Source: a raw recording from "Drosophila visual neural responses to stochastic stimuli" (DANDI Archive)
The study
The authors image motion-detection neurons in the optic lobe of living fruit flies during visual stimulation, and alter single cell types to ask how input timing affects the speed tuning of motion detection. T4 (light edges) and T5 (dark edges) are direction-selective; T4 receives excitation from Mi1 and Tm3 and inhibition from Mi4 and the amacrine cell CT1.

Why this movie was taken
It is one recording of many, from a female whose CT1 is synaptically blocked by tetanus toxin; other flies serve as genetic controls. T4 and T5 express GCaMP6f (brighter when calcium rises). Left: fluorescence, fixed contrast. Right: dF/F against each pixel's 25th percentile in the clip, -99.1% (black) to +457.6% (white), dim pixels damped. The clip covers 0 to 59.69 s in 195 frames, each averaging 4 raw frames (about 0.31 s, assuming 13 Hz; the series header says 3 Hz), from the first 780 of 12762. Frames were already motion-corrected and 142 raw frames were moved back, so black margins and jumps can occur. Stripes or uniform flicker are probably stray stimulus light. The stimulus shown and its times, and the scale, are not recorded; bleaching is uncorrected.

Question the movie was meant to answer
With CT1 output blocked, does calcium in T4 and T5 change during the session, where and when?

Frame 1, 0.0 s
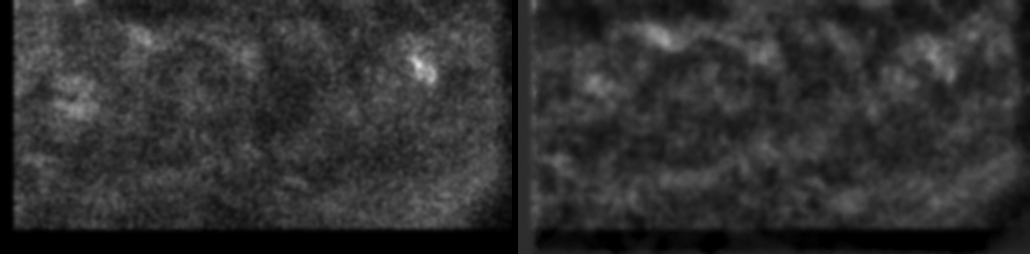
T4 and T5 are the fly's first strongly direction-selective neurons: T4 dendrites in the medulla read moving light edges, T5 dendrites in the lobula read dark edges, and from other work both send axons to four lobula plate layers, one per preferred direction (PMC7069908). A T4 cell compares Mi1 and Tm3 excitation with spatially offset inhibition from Mi4 and CT1, a single huge GABAergic amacrine cell that also contacts T5. Here tetanus toxin, which cleaves synaptobrevin, should stop CT1's vesicle release, so that arm of inhibition is missing while CT1 itself remains. The experiment asks how T4 and T5 calcium behaves without it; one fly without a control cannot show what the loss changes.

At the start, most of the labelled neuropil sits near its low-calcium reference, with weak, diffuse GCaMP6f signal. The tissue lies displaced from its usual position, so the dF/F panel compares it with the wrong reference and cannot show which patches are active. Followed with the tissue, only the brightest compact patch, probably a cluster of axon terminals or dendrites, is clearly above its own low level, by about 20 to 60%; the other clusters are within about 20% of theirs and are probably rich in indicator. The central neuropil is quiet. The neuropil layer cannot be identified, T4 cannot be told from T5, and whether a stimulus is on is unknown.

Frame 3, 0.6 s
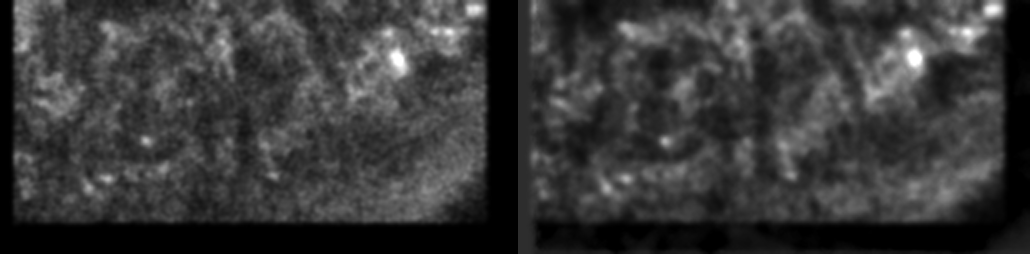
Calcium is probably rising in several scattered groups of T4/T5 processes, most strongly in the compact patch that was already brightest. The clearest evidence is the second half of the interval, when the tissue holds still: this patch grows brighter in fluorescence and dF/F, a cluster near the tissue edge beside it brightens too, and a few small spots, perhaps single boutons or neurite swellings, appear in the far, previously quiet neuropil. Neighbouring neuropil stays dim, so this is local rather than a uniform flash of stray light. Mi1 and Tm3 excitation opening voltage-gated calcium channels could produce such local signals, but a slight change in focus could also bring bright processes into view.

The first half shows a shift of the brain or its alignment, so its changes cannot be read as calcium. The diffuse, quiet look I described at 0.0 s was probably partly movement blur. Whether lost CT1 inhibition contributes cannot be judged here.

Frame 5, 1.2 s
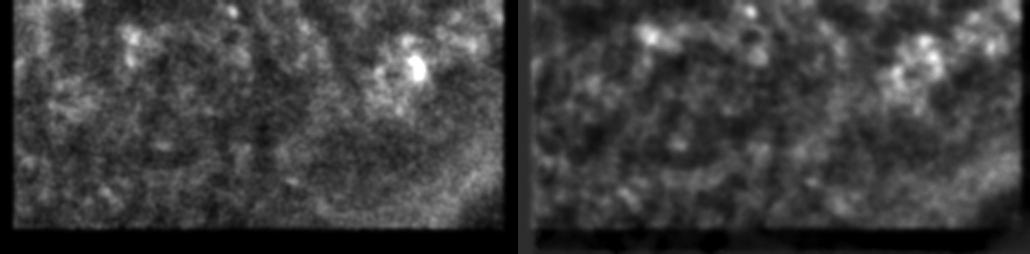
A cluster of T4/T5 processes on the side of the neuropil opposite the brightest patch probably shows a brief calcium rise. It stands about 20% above its low level at 0.6 s and 60% above at 0.9 s, then holds near 55%, while its surroundings change less. A burst of visual excitation opening calcium channels would fit, but so would bright processes passing through focus: the small spots in the far neuropil fade and the fine texture changes over the same interval.

The brightest patch is probably still gaining calcium. Its dF/F appears to fall, but the tissue and its margins have moved over other reference pixels; followed with the tissue, the core goes from about 75 to 100% above its low level between 0.6 and 1.2 s and the part below it from about 110 to 155%. Fluorescence is therefore the safer guide. Most of the remaining tissue is only about a quarter to a third brighter than at its lowest, which could be a broad, shallow calcium rise or a plane with more indicator. Nothing here can be attributed to CT1 silencing.

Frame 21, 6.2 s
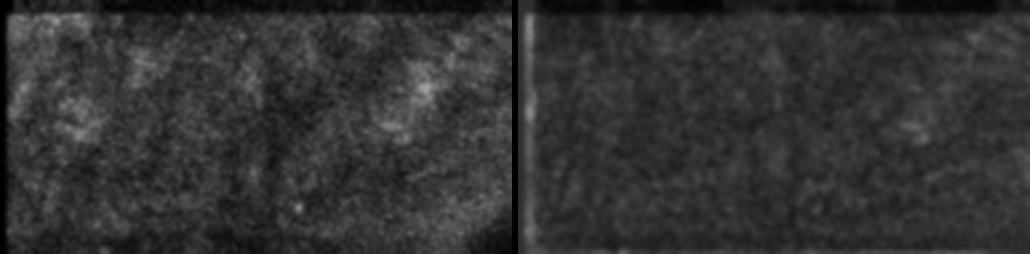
T4/T5 processes probably share a broad, modest calcium rise around 3.7 to 4.3 s, with stronger local signals on top, and then settle. The resting structures go from about 1.2 to 1.4 to 1.5 times their low level and back to about 1.1 by 5.2 s. They scale up with their own pattern while staying in place, which speaks against added stray light, although a slow drift into a brighter plane could do the same. The cluster opposite the brightest patch and parts of the central neuropil lead at 3.7 to 4.0 s. The processes around the brightest patch follow, reaching nearly three times their low level at 4.3 s, and a thin neurite near the far edge is bright at 4.6 s. Shared visual excitation, with calcium then cleared, would fit.

The patch fades step by step to about a quarter of that rise by 5.8 s, before the jump, so calcium clearance, perhaps with drift, explains its loss better than a sudden change of focus. The collapse of dF/F at 6.2 s is different: it coincides with the tissue returning to its reference position, so it is not renewed inhibition. The clusters remain visible in fluorescence at almost zero dF/F, so they are partly indicator-rich at rest.

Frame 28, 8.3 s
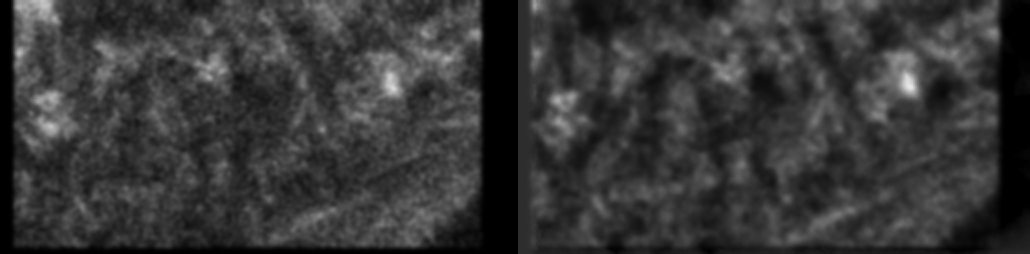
T4 and T5 calcium stays near its low reference from 6.2 to about 7.7 s, so losing CT1 output does not leave these processes persistently or visibly bursting here. The patches keep nearly constant fluorescence while their dF/F stays flat, and a small bright spot in the far neuropil, probably a bouton or neurite swelling, persists without a dF/F rise. These look like indicator-rich structures at rest. Intact Mi4 inhibition, or simply no effective stimulus, could keep them quiet.

At 8.0 to 8.3 s the brain or its alignment shifts. The core of the brightest patch, clusters across the neuropil and oblique neurites then sharpen together, and dF/F takes on the same texture as the fluorescence. That texture is mostly mismatched reference pixels, not synchronous excitation: followed with the tissue, it largely vanishes. What remains is a modest rise, about 30% in the core and about as much in the cluster on the opposite side. Such a shared change fits a sharper or different plane at least as well as calcium entry in the core, so this frame does not show whether the core's earlier dimming was clearance or lost focus.

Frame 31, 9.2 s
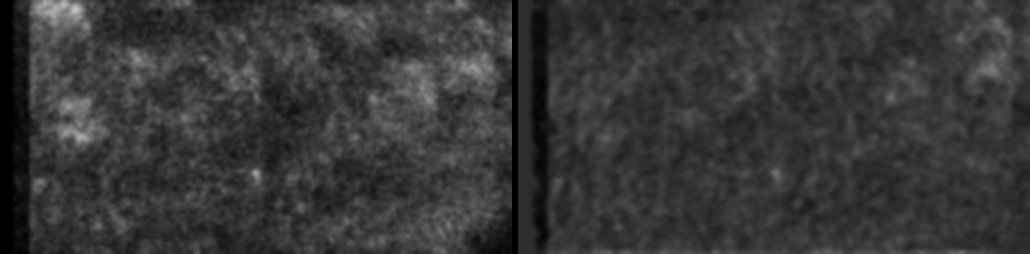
T4 and T5 return to a mostly low-calcium state, and the bright core probably loses calcium rather than vanishing with the jump. Followed with the tissue, the core stands about 50% above its low level at 8.6 s, 30% at 8.9 s and 17% at 9.2 s, while the cluster on the opposite side holds near 30%. Much of the fading precedes the alignment jump between 8.9 and 9.2 s, and GCaMP6f can decay on this timescale; a slow drift of plane could still contribute. The flattening of dF/F at the jump only shows that the earlier mottled texture came from mismatched reference pixels, not from synchronous excitation.

The processes near the tissue edge go the other way, from about 25 to 45% above their low level over the same half second. They are probably starting to gain calcium through local excitation, although residual misalignment could contribute. With CT1 output blocked, T4/T5 again show no sustained widespread activity.

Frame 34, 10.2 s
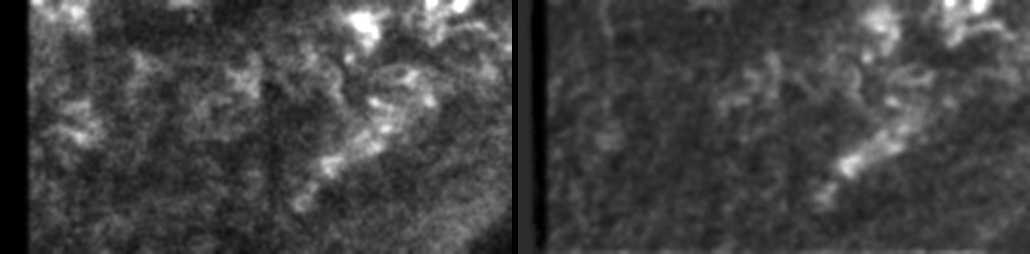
A group of T4/T5 processes is probably showing a real calcium rise, the most convincing so far. The tissue holds nearly still from 9.5 s, while both fluorescence and dF/F climb in sequence: first the processes near the tissue edge, then a compact cluster beside them and a weaker central one, and by 10.2 s an elongated oblique band that was barely visible at 9.8 s. The clusters on the opposite side stay steady or dim slightly, arguing against stray light or a global refocus.

This staggered local recruitment would fit excitation opening calcium channels as a visual feature crosses neighbouring retinotopic columns, but the stimulus is unknown. The band could be part of one direction layer or a row of dendrites. Some focus drift remains possible, since the small far bouton fades. The compact cluster is a separate site from the earlier bright core, which stays only weakly raised, so a different group of processes is responding. Whether missing CT1 inhibition enlarges this response cannot be told here.

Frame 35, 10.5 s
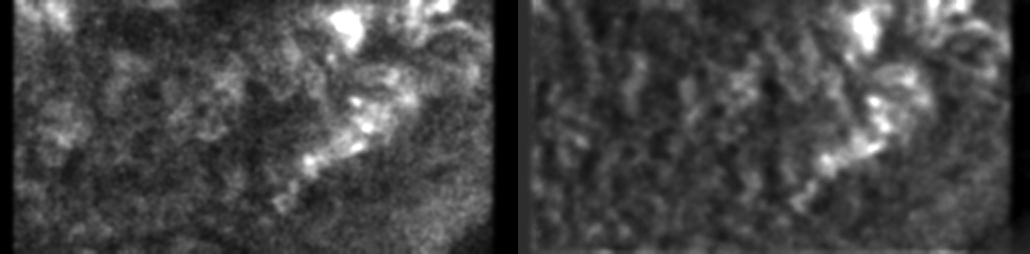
The recruited T4/T5 processes gain still more calcium over the next 0.3 s, and the rise now includes the whole oblique band. Followed with the tissue, the compact cluster near the tissue edge goes from about 190 to 240% above its low level, and the band from about 120 to 165%, most strongly in its upper part beside the resting patch. The edge processes level off. Continued excitation outpacing clearance in the cluster and band, with entry and clearance in balance at the edge, would fit.

The brain or its alignment also shifts sideways here, and dF/F becomes mottled across the whole neuropil. That general mottling is mismatched reference pixels, but the band's gain survives when position is matched. Clusters on the opposite side dim, so focus may have changed a little, yet a refocus would have to brighten only the recruited group. The response is local, but says nothing about how CT1 loss shapes it.

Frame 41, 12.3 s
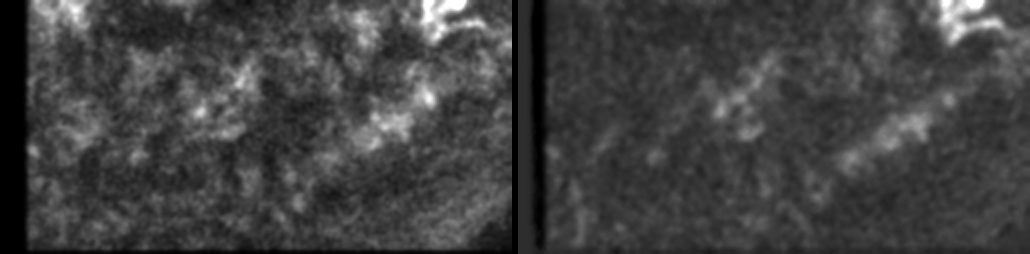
The recruited T4/T5 processes change at different rates, so the response is reshaped locally rather than ending all at once. With the tissue nearly still from 10.8 to 12.0 s, the compact cluster loses over a third of its signal by 11.1 s and stays lower, while the oblique band fades more slowly, its far tip most clearly, and its upper part fluctuates. Fading excitation followed by calcium clearance would fit, as GCaMP6f can decay this fast. The central cluster, by contrast, brightens at 10.8 s and persists, which could mean new local excitation or a slight refocus.

At 12.3 s the alignment jumps back and the mottled dF/F vanishes, confirming that it was mostly mismatched reference pixels. The band and central cluster still stand above that flat background. The processes at the tissue edge are not recovering but rising again, from about 170% above their low level at 11.1 to 11.7 s to about 220% now, so excitation there is probably renewed or continuing. Some T4/T5 processes can therefore recover without CT1 output, but whether recovery is slowed needs control flies.

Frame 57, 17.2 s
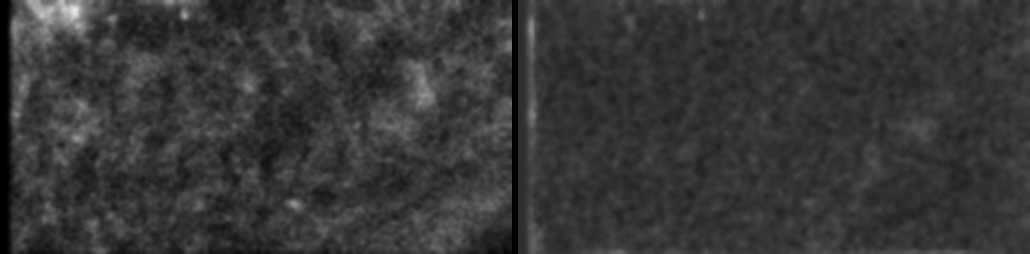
The T4/T5 processes that were recruited around 10 s return almost to their low-calcium reference, group by group and not smoothly. The central cluster has largely faded by 13.2 s, while the oblique band shrinks to its upper part, which lingers and fluctuates until about 16.3 s before dimming. The processes at the tissue edge first peak, at about 250% above their low level at 12.6 to 12.9 s, then halve by 13.8 s, rebound to about 220% at 14.5 s, fall by 15.1 s and flare weakly once more at 16.0 s. Repeated bursts of excitation, each followed by calcium clearance, would explain this better than one slow decay, which would also outlast typical GCaMP6f kinetics; small changes of plane at the tissue margin could add to the swings.

The small far bouton is visible again by 13.5 to 13.8 s with little dF/F, as in earlier quiet periods, and coexists with both bright and dim edge processes, arguing against one simple focus switch. The cluster on the opposite side stays bright with flat dF/F, again indicator-rich at rest. Without CT1 output, recovery is therefore possible, though its normal speed is unknown here.

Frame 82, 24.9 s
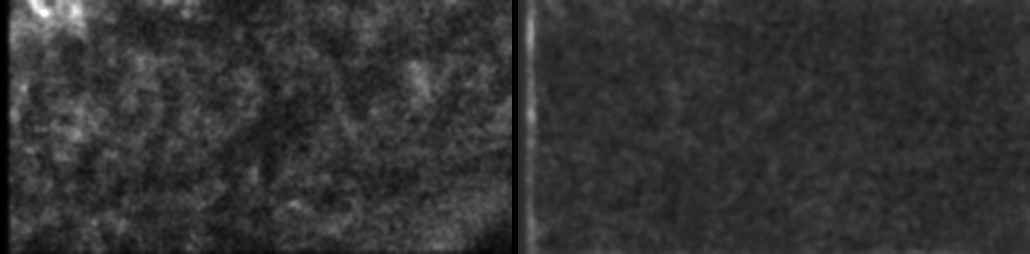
Several separate groups of T4/T5 processes are probably recruited one after another in a brief wave of calcium, more widespread than the rise near 10 s. After a quiet spell broken only by a faint ring-like group at 19.4 s, a curved chain of bouton-like swellings and processes near the tissue edge brighten at 20.0 to 20.3 s. The core of the resting patch peaks at 20.6 to 20.9 s with a long thin neurite, a central stack of swellings at 20.9 to 21.2 s, and a small two-lobed process below it with spots in the opposite cluster at 21.2 to 21.5 s. All are nearly gone by 21.8 to 22.2 s, and the neuropil is still quiet at 24.9 s. Excitation crossing neighbouring retinotopic columns, opening calcium channels and followed by clearance, would fit this order.

The oblique band of the 10 s response stays dark, so a partly different set is involved. The sparse, staggered pattern within still tissue argues against stray light or wholesale refocus. The core's flash amid stable landmarks also shows that its brightness can change without a change of plane. The whole wave lasts about 2 s, so CT1 output is not required for quick recovery here, though the effect of losing it remains unknown.

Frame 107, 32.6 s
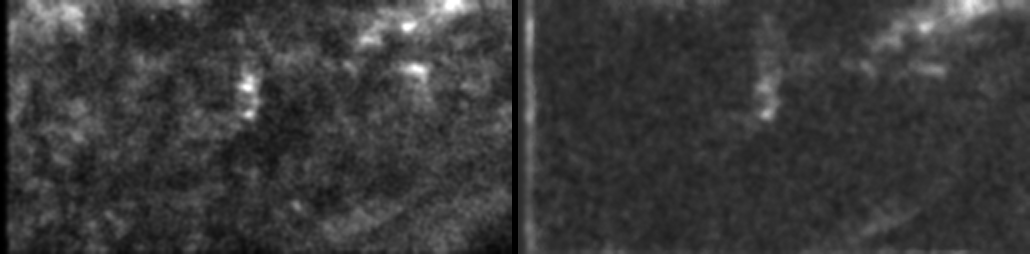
Groups of T4/T5 processes are probably excited in turn, in several short episodes. From 25.5 to 26.5 s a ring-like group in the lower neuropil, part of the oblique band and small central spots brighten, then fade by 26.8 to 27.4 s, although a slight texture change leaves some room for refocusing. A second sequence is clearer: the site of the curved chain brightens at 29.8 s, a central cluster at 30.5 s, the tissue-edge processes and the core of the resting patch at 31.1 to 31.4 s, and a compact central pair of swellings at 32.0 to 32.3 s. At 32.6 s the pair persists while the core, the edge processes and the compact cluster beside them brighten strongly again.

The chain, edge, core and central sites are the ones that responded near 20.9 s, so the same processes can be recruited repeatedly. The landmarks elsewhere hold their position and brightness at 32.3 to 32.6 s, so calcium entry and clearance explain the last changes better than refocusing, perhaps as features cross retinotopic columns. Local, repeated responses therefore appear possible without CT1 output; whether they are abnormally large cannot be judged.

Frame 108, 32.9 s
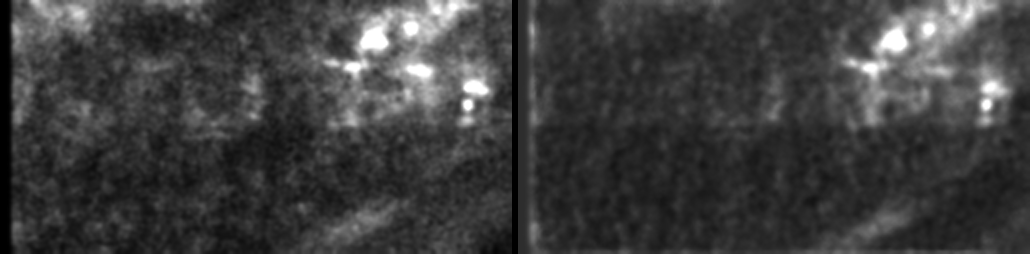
T4/T5 processes around the resting patch probably gain calcium strongly and together, continuing the rise at 32.6 s. Within 0.3 s the compact cluster becomes a large swelling, about two to three times its resting level, with a small neighbour; the core and its elongated process roughly double their rise; a chain of swellings in previously dim neuropil reaches about three times its resting level. The edge processes climb further. Synchronous excitation opening calcium channels could do this. The landmarks on the opposite side keep their position and brightness, which speaks against a change of plane or stray light.

A straight step across the field is not biology: tissue below it has three quarters of its usual brightness, as expected if one of the four averaged raw frames lost its lower half. The chain ends close to that line and may be cut by it. The central pair of swellings fades at the same time, by more than half, probably through calcium clearance. The burst is local and follows another at the same sites, but whether CT1 loss enlarges it cannot be told.

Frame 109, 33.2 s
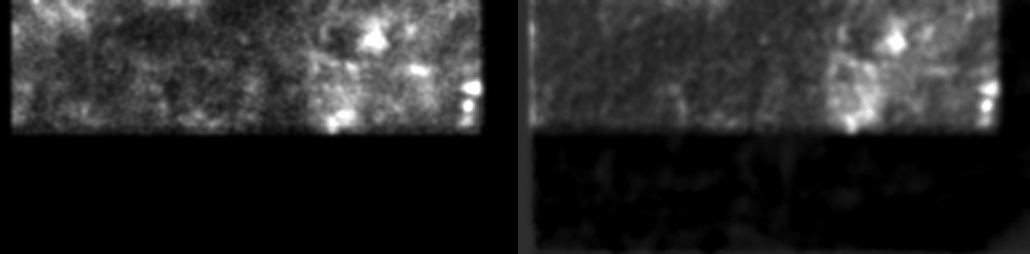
Nothing here shows T4/T5 falling silent: the lower half of the neuropil has no data because the frames were moved by about half a field, so its black dF/F is not a calcium loss. The margin lies almost exactly where the straight step was at 32.9 s, as expected if that average already contained one such frame.

Within the remaining strip the activity moves on. The edge processes lose about half of their signal, the core and its elongated process about a quarter, and the large swelling a little, while the chain of swellings stays as bright as before and a compact pair below brightens to about three times its resting level. Calcium clearance in some T4/T5 processes and entry in others could do this within 0.3 s. The strip's landmarks stay in place and unchanged in brightness, so a change of plane or wrong reference pixels explain it less well. With half the field missing, the full extent of the burst cannot be judged, and it is no measure of excess excitation without CT1 output.

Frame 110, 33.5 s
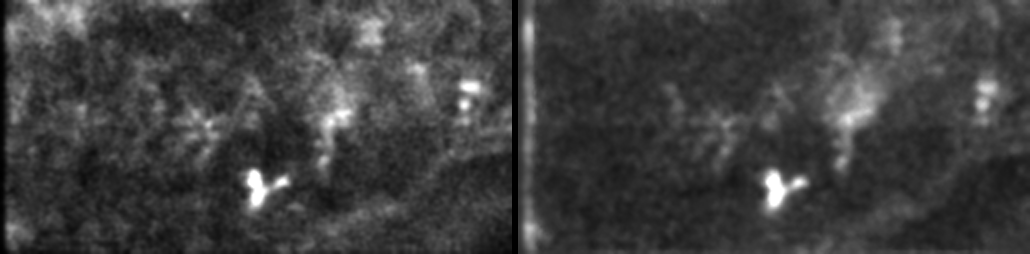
The T4/T5 processes in the strip visible at both times probably lose calcium together, while a separate branched process is now intensely bright. The large swelling, a small neighbouring spot and the elongated process fall by nearly half in fluorescence and dF/F, and the chain of swellings by about a fifth, all staying in place. Clearance after brief excitation would fit, but a plane drifting slightly could also dim them together. The compact pair dims less and is now seen to continue into a descending neurite, so it was probably the upper end of one process.

The lower neuropil is imaged again, mostly dark except for a Y-shaped swelling with a short branch, the brightest structure here. It was dark at 32.9 s, and this area had no data at 33.2 s, so it brightened within about 0.6 s. It lies where a smaller two-lobed process lit up near 21.5 s, so this is probably strong calcium entry into a bouton or neurite junction that had responded before. A star-like branched cluster beside it also begins to brighten. This spatially restricted spread argues against general T4/T5 overexcitation without CT1 output.

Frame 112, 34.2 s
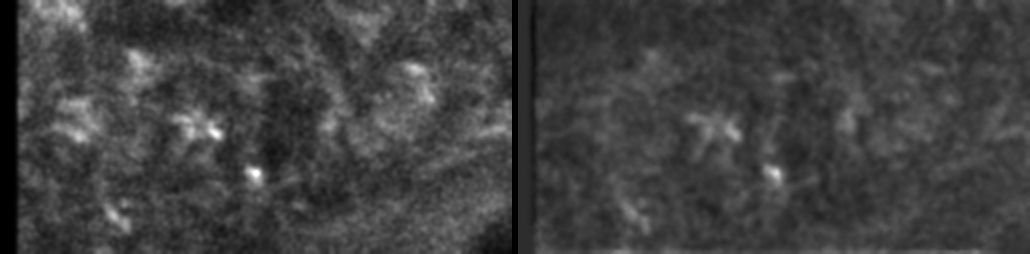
The Y-shaped T4/T5 process dims abruptly, through calcium clearance, a shift of plane, or both. It stays intensely bright until 33.8 s, then loses at least two thirds of its signal within about 0.3 s: its lower lobe and side branch nearly disappear, and a compact spot remains at its upper end. Purified GCaMP6f decays with a half-time near 0.3 s (PMC10234427), so clearance alone is at the limit for such a drop. The tissue is briefly blurred at 33.8 s and sharpens again at 34.2 s, which supports a change of plane as a contributor, although landmarks move little sideways.

Meanwhile the branched cluster beside the Y fills in and brightens nearly fourfold over its earlier rise at 33.8 s, then falls by more than half, while the descending neurite and the swellings at the tissue edge keep dimming. With the Y still in place at 33.8 s, excitation passing to this group, with clearance in the others, is plausible. At 34.2 s resting structures across the field are about 1.2 to 1.4 times their low level, including the upper oblique band, so a broad, modest rise or a brighter plane remains. There is no sustained overexcitation despite blocked CT1 output.

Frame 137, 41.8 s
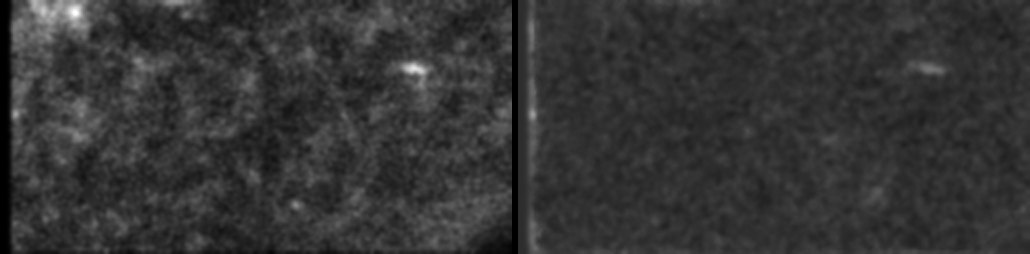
One more T4/T5 group responds before about five seconds of mostly low calcium, then a small process becomes active. The oblique band beside the resting patch rises to about 130% above its low level in its upper part at 34.5 s, with the edge processes weaker, then fades to about half by 35.4 s and a quarter by 36.6 s. The branched cluster and the remnant of the Y decline over the same seconds, the Y's faint upper spot being the last to go, by 36.0 s. The landmarks stay in place throughout, so calcium clearance explains this gradual, staggered loss better than a jump in focus.

From 36.6 to 41.5 s little rises beyond a faint cluster in the lower neuropil, about 30% above its low level at 38.5 to 39.1 s and gone soon after. At 41.8 s a short, elongated process at the edge of the resting patch, at the site that lit up at 32.6 to 33.2 s, brightens sharply in both measures while the far bouton stays put, favouring local calcium entry over wholesale refocus. Blocking CT1 output therefore does not keep these cells continuously active here, though an ineffective stimulus could also explain the quiet.

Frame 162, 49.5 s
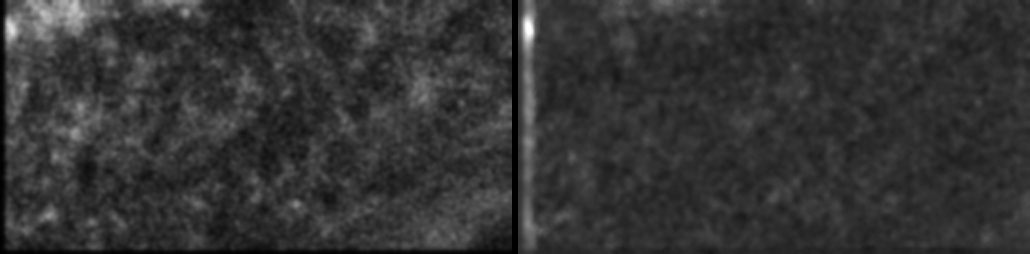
A connected group of T4/T5 processes in the lower neuropil probably undergoes the most clearly structured calcium rise of this clip, in two waves. A looped process with ascending neurites appears at 42.2 s and gains intensely bright swellings by 43.1 to 43.4 s, about 160% above its low level in fluorescence and dF/F. By 44.0 to 44.3 s it has lost half of this, the swellings and upper neurites fade, and the elongated process seen at 41.8 s is gone. Then, at 44.6 to 45.2 s, the loop brightens again to about 150%, now with a larger outline around it and a hooked branch inside, before fading from 45.5 s. Excitation, clearance and a second excitation that recruits neighbouring parts of the arbor or another cell would fit. The landmarks keep their position and brightness throughout, arguing against a drifting plane.

The group is back near its low level by 46.8 s, before the misalignment that mottles dF/F at 47.1 s, so its loss is recovery rather than a registration effect. T4/T5 then stay quiet to 49.5 s. This activity ends without CT1 output; whether it is abnormally strong or long is unknown.

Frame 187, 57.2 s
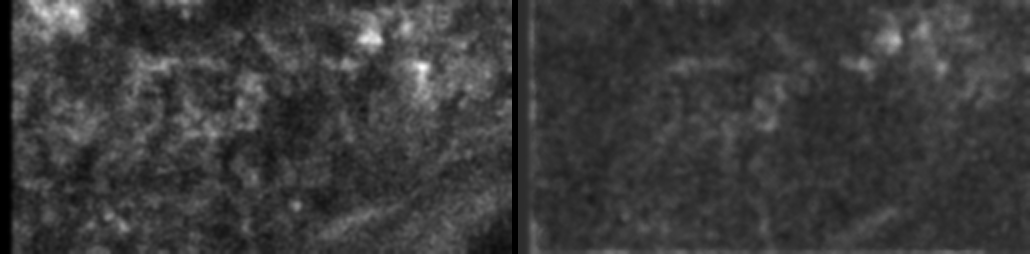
T4 and T5 stay near their low-calcium reference for about four more seconds, then separate groups of processes are probably excited one after another. Little changes to 53.5 s; at 54.5 to 55.4 s the opposite cluster brightens by about a third and a few spots and a thin neurite rise faintly. A compact central stack of swellings, the site active near 21 s and 32 s, appears at 55.7 s and peaks at 56.3 s at more than three times its low level in fluorescence and dF/F, with fainter processes below it. It loses half of that within 0.3 s, a fall as fast as GCaMP6f normally allows, while the resting patch and the tissue's position hold steady. Local calcium entry and clearance fit better than wholesale refocus.

By 57.2 s the stack has mostly faded, leaving a weaker, thin network, while the core of the resting patch with its elongated process, a compact cluster near the tissue edge and a thin process across the neuropil brighten. The landmarks remain in place, so a shift of excitation between groups is the likely reading. The quiet spell and the stack's fast recovery again show no sustained overexcitation without CT1 output, but the stimulus is unknown and a control is missing.

